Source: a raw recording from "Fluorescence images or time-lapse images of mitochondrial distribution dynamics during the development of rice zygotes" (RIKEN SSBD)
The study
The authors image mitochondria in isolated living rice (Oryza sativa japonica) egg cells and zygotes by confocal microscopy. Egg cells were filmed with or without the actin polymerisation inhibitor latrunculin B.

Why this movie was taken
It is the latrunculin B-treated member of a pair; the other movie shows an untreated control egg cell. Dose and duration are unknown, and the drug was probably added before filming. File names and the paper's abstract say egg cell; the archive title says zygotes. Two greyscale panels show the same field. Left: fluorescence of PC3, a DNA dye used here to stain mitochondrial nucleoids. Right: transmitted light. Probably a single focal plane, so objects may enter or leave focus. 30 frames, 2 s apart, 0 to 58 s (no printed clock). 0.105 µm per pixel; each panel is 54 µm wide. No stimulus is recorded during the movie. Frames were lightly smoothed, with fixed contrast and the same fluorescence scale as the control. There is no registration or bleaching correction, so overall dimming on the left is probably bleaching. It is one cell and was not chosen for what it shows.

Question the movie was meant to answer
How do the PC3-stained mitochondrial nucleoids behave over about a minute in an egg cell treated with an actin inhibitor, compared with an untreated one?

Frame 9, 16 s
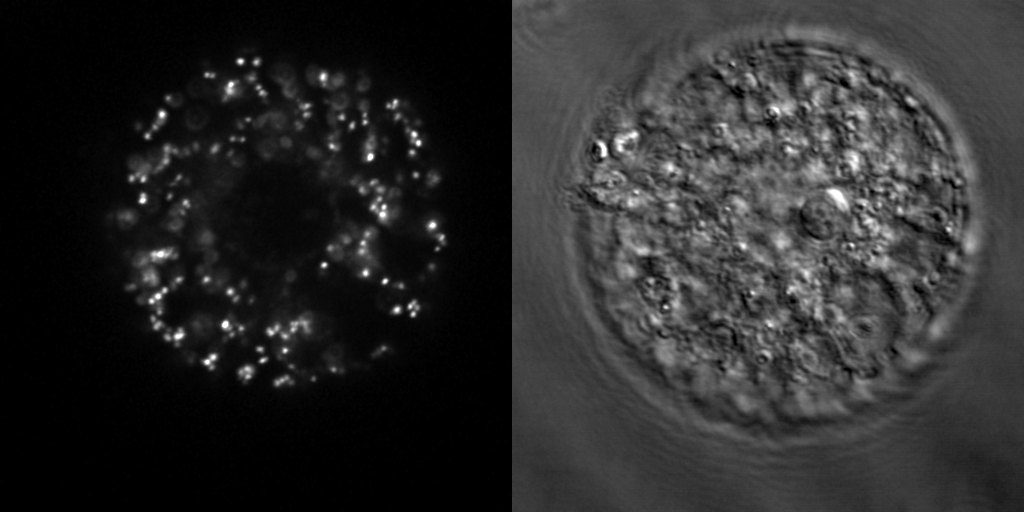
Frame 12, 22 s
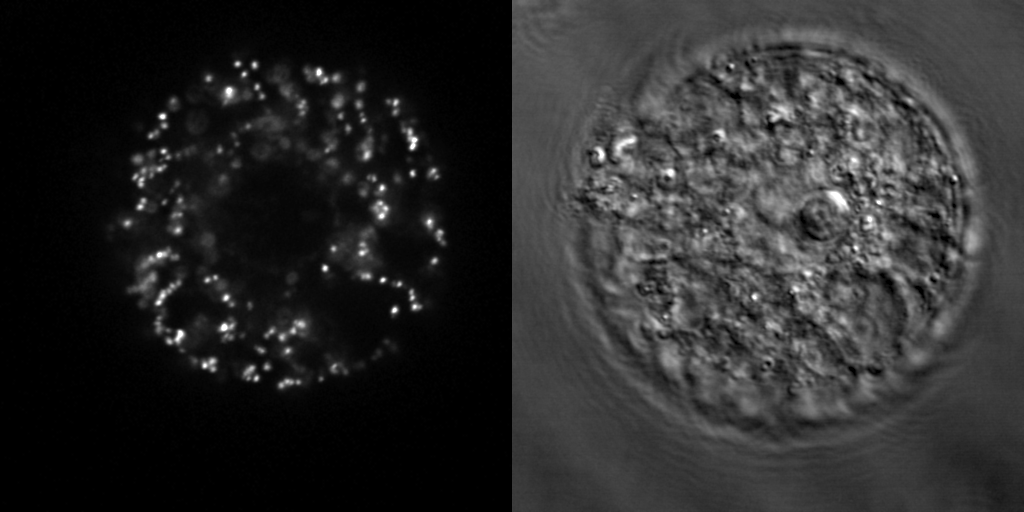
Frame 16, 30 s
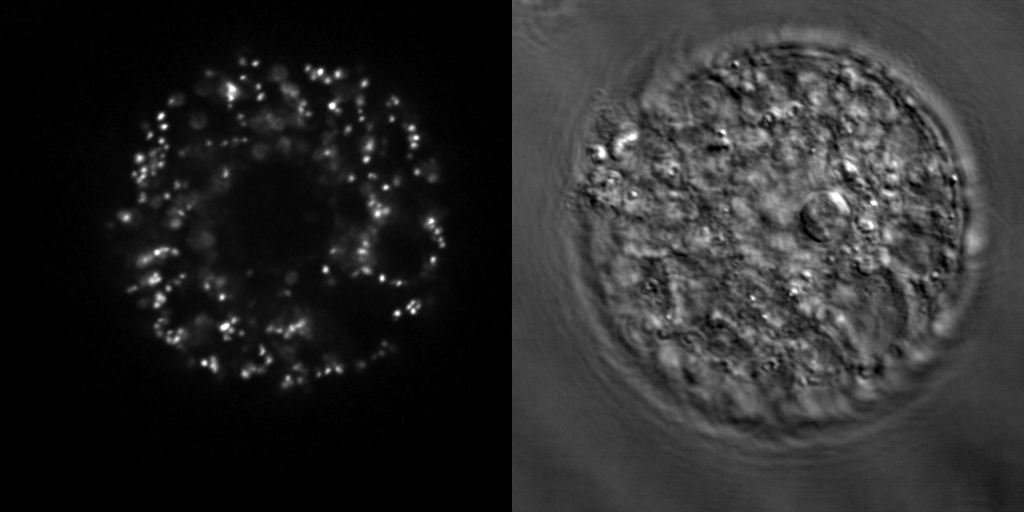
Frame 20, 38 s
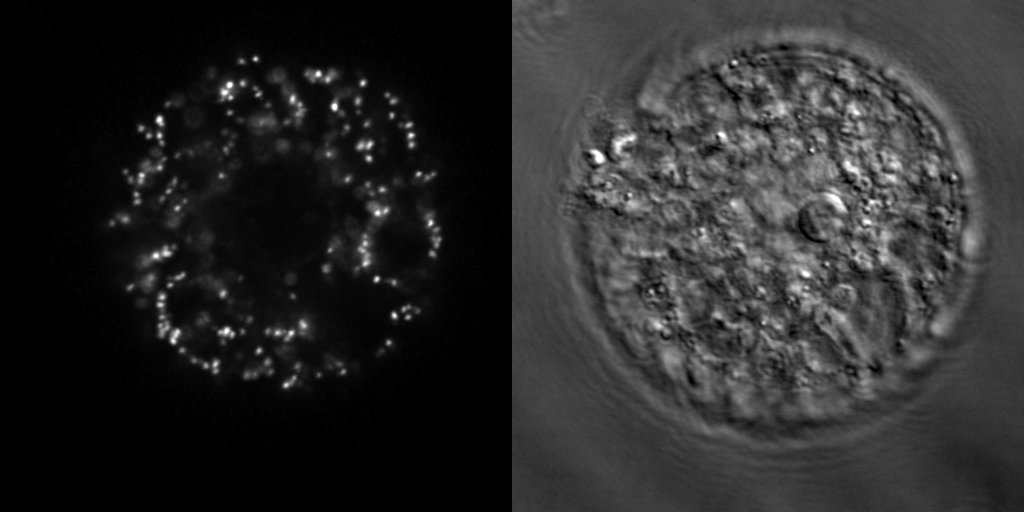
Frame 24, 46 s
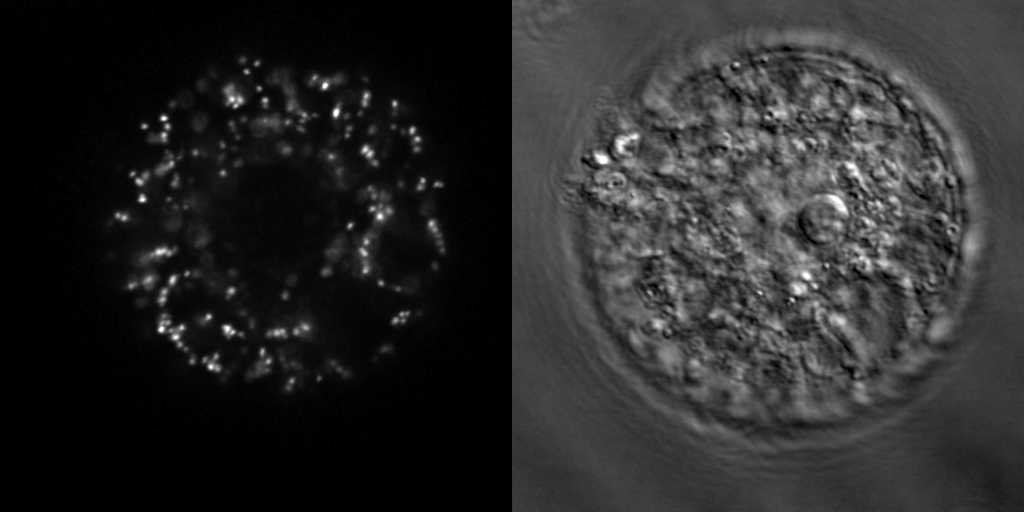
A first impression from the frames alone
A few bright nucleoids stay pinned for 30-40 s while their neighbours reshuffle. Seen in frames: three bright PC3 points keep their places by eye, shifting less than about 1 µm. One lies at the nuclear margin (16 to about 54 s, dimming late), one in the far peripheral cytoplasm (about 22-58 s) and one in the cytoplasm beneath the nuclear zone (14 to about 54 s). Rows and clusters around each of them form and dissolve in that time. Established knowledge: plant mitochondria can associate with other membranes such as the ER. Inference: uniform jostling in thin cytoplasm would not by itself predict fixed individuals among mobile neighbours. Actin-independent tethers (nuclear envelope, ER or tonoplast) or larger, higher-drag mitochondria could explain them. The fixed ones look unusually bright, so nucleoid content and mobility may be linked.

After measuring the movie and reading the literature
Three "pinned" nucleoids are not one special class
In one actin-inhibited rice egg cell, two of three bright mitochondrial DNA spots reported as pinned do stay nearly in place but one of those moves no less than many other trackable spots, the third is a rearranging cluster, and a single spot beside the nucleus may be confined for a reason the movie cannot show.

The first reader saw three bright nucleoids that seemed pinned in a latrunculin-treated rice egg cell and proposed tethers, drag, or a link between DNA content and mobility. Tests needing other data come first: no second treated cell, membrane marker or z-stack exists, so cause and repeatability are untested.

Two of the three sites persist within 1 µm. A point at the nuclear margin stays within 0.45 µm over frames 8-28, though it dims and blurs in frames 20-25. A bright body below the nucleus stays within 0.69 µm but touches alternating smaller points. The third, as best I can match it, is a cluster that rearranges.

They do not form a class. Among 97 long tracks they rank at the 5th, 28th and 91st percentiles of spread; 78 of 97 stay within 1 µm, or 49 of 54 and 78 of 125 with shorter and longer linking limits. Brightness does not predict spread at any limit. Bright spots are easier to follow: 31% of the brightest quartile are lost within 20 s against 72% of the dimmest. That an eye therefore picks bright, persistent spots is inference. Nearly half of all starts (377 of 781) are lost, so nothing here describes every nucleoid.

Several measurements go the other way. The one-component fit cannot exclude a small confined group, since it finds a site-1-like 8% minority in only 4 of 100 simulations. Spread exceeds a homogeneous simulation. Persistent positions are 16% against 1.4% for displaced positions. Confined tracks number 7 of 93 against 2.4 simulated (P 0.03) and 5 of 120 against 0.7 at the longer limit, but 4 of 52 against 3.2 (P 0.41) at the shorter, and 5 of the 7 lie in the crowded half. The nuclear-margin point has ordinary 2 s steps and a flattening MSD: confinement is plausible there, high drag is not favoured. Crowding, swaps and tethers remain open.

The tracker can see immobility: injected static spots give spread below 0.01 µm. Smoothing in one optical section can merge touching spots into an apparent fixed point, and some pixels are saturated.

The one control cell has larger spread (0.57 against 0.37 µm) and 1 against 32 persistent positions, but links less well.

The source paper was not found. Nearest is actin-independent wiggling of plant mitochondria (PMC7935954); ER attachment has been tested in latrunculin B-treated tobacco cells (PMC7125145). What is left as new is a measurement in one rice egg cell, with one possibly confined nucleoid of unknown cause.

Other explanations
1. A confined or tethered minority including site 1. For: at exactly matched thresholds and gaps, 16 s MSD of 0.12 µm² or less occurs in 7 of 93 tracks (simulated mean 2.4, P 0.03), 5 of 120 at the longer radius (0.7, no run of 200 as high), and MSD exponent below 0.15 in 8 of 93 (1.5, no run as high). Against: with the shortest radius it is 4 of 52 (3.2, P 0.41) and 2 of 52, no excess; 5 of the 7 are in the more crowded half, where swaps can flatten MSD (all); no relation to nuclear distance (rho 0.07, p 0.48). Cause untested: no membrane marker. About 0.15 as a real tethered class; crowding is an equal alternative.
2. Larger, higher-drag mitochondria. Against: site 1's 2 s MSD (0.085) is normal (mean 0.092); brightness has no relation to 16 s MSD (rho -0.09, p 0.38). For: a weak relation to 2 s MSD (rho -0.24, p 0.02), which poorer localisation of dim spots could cause. Mitochondrial size is not imaged. About 0.05.
3. Different nucleoids occupying one place in turn. Supported at site 2, possible for late site 1 and site 3; untestable at 2 s in one plane.
4. Recording artefact. Consecutive-frame correlations are 0.84-0.89, no duplicates, small drift. About 0.01.

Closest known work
Nearest: PMC7935954 (passages read): Arabidopsis mesophyll mitochondria show F-actin-independent short-distance wiggling, separated from directed movement by MSD; cites earlier wiggling under F-actin drugs. Same: residual local motion without actin. Differs: leaf cells, chloroplast association, no nucleoids. Left as new: only the measurement of nucleoid spots in one rice egg cell.
PMC7125145 (passages read): mitochondrion-ER attachment probed by optical trapping in latrunculin B-treated tobacco leaf cells. Same: the proposed actin-independent ER tether. Differs: cell type, ER marker, direct test.
PMC10095797 (passages read): Arabidopsis zygote mitochondria become clusters of dots after latrunculin B. Differs: no seconds-scale tracking in the passages read.
PMC8113587 (passages read): dye family; PC1 spots shown in mitochondria. Differs: no mobility in the passages read.
PMC13012880 (one passage read): mentions wiggling near chloroplasts.
PMC9513094 (not opened, abstract seen): plant ER-mitochondrial contact proteins.

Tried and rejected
Came out against my reading or could not be run, first: the BIC test cannot detect a site-1-like 8% minority (4 of 100), so I no longer use it as refutation; the share within 1 µm and the excess of confined tracks both change with link radius; 377 of 781 starts are lost within 20 s; no second treated cell, membrane marker or z-stack exists.
Also: long-track persistence alone is survivorship-biased, so all-detection outcomes and occupancy were added. My earlier confined-track comparison used slightly different thresholds for data and simulation; a check uses the same. The script of a check stopped on a percentile error and was rerun. Site 2 as one fixed nucleoid was rejected from crops.
Processing: one optical section, Gaussian smoothing and an 8-bit gamma display. Smoothing merges touching spots, which could make a cluster look like one bright fixed point (sites 2 and 3). Gamma was undone for measurement, but 22-315 pixels per frame are at 254 or above, so the brightest spots are compressed and a brightness link at the top end is poorly tested. Mean and percentile projections only located sites; no measurement uses them. Picking three spots from about 190 detections per frame is itself excerpting.

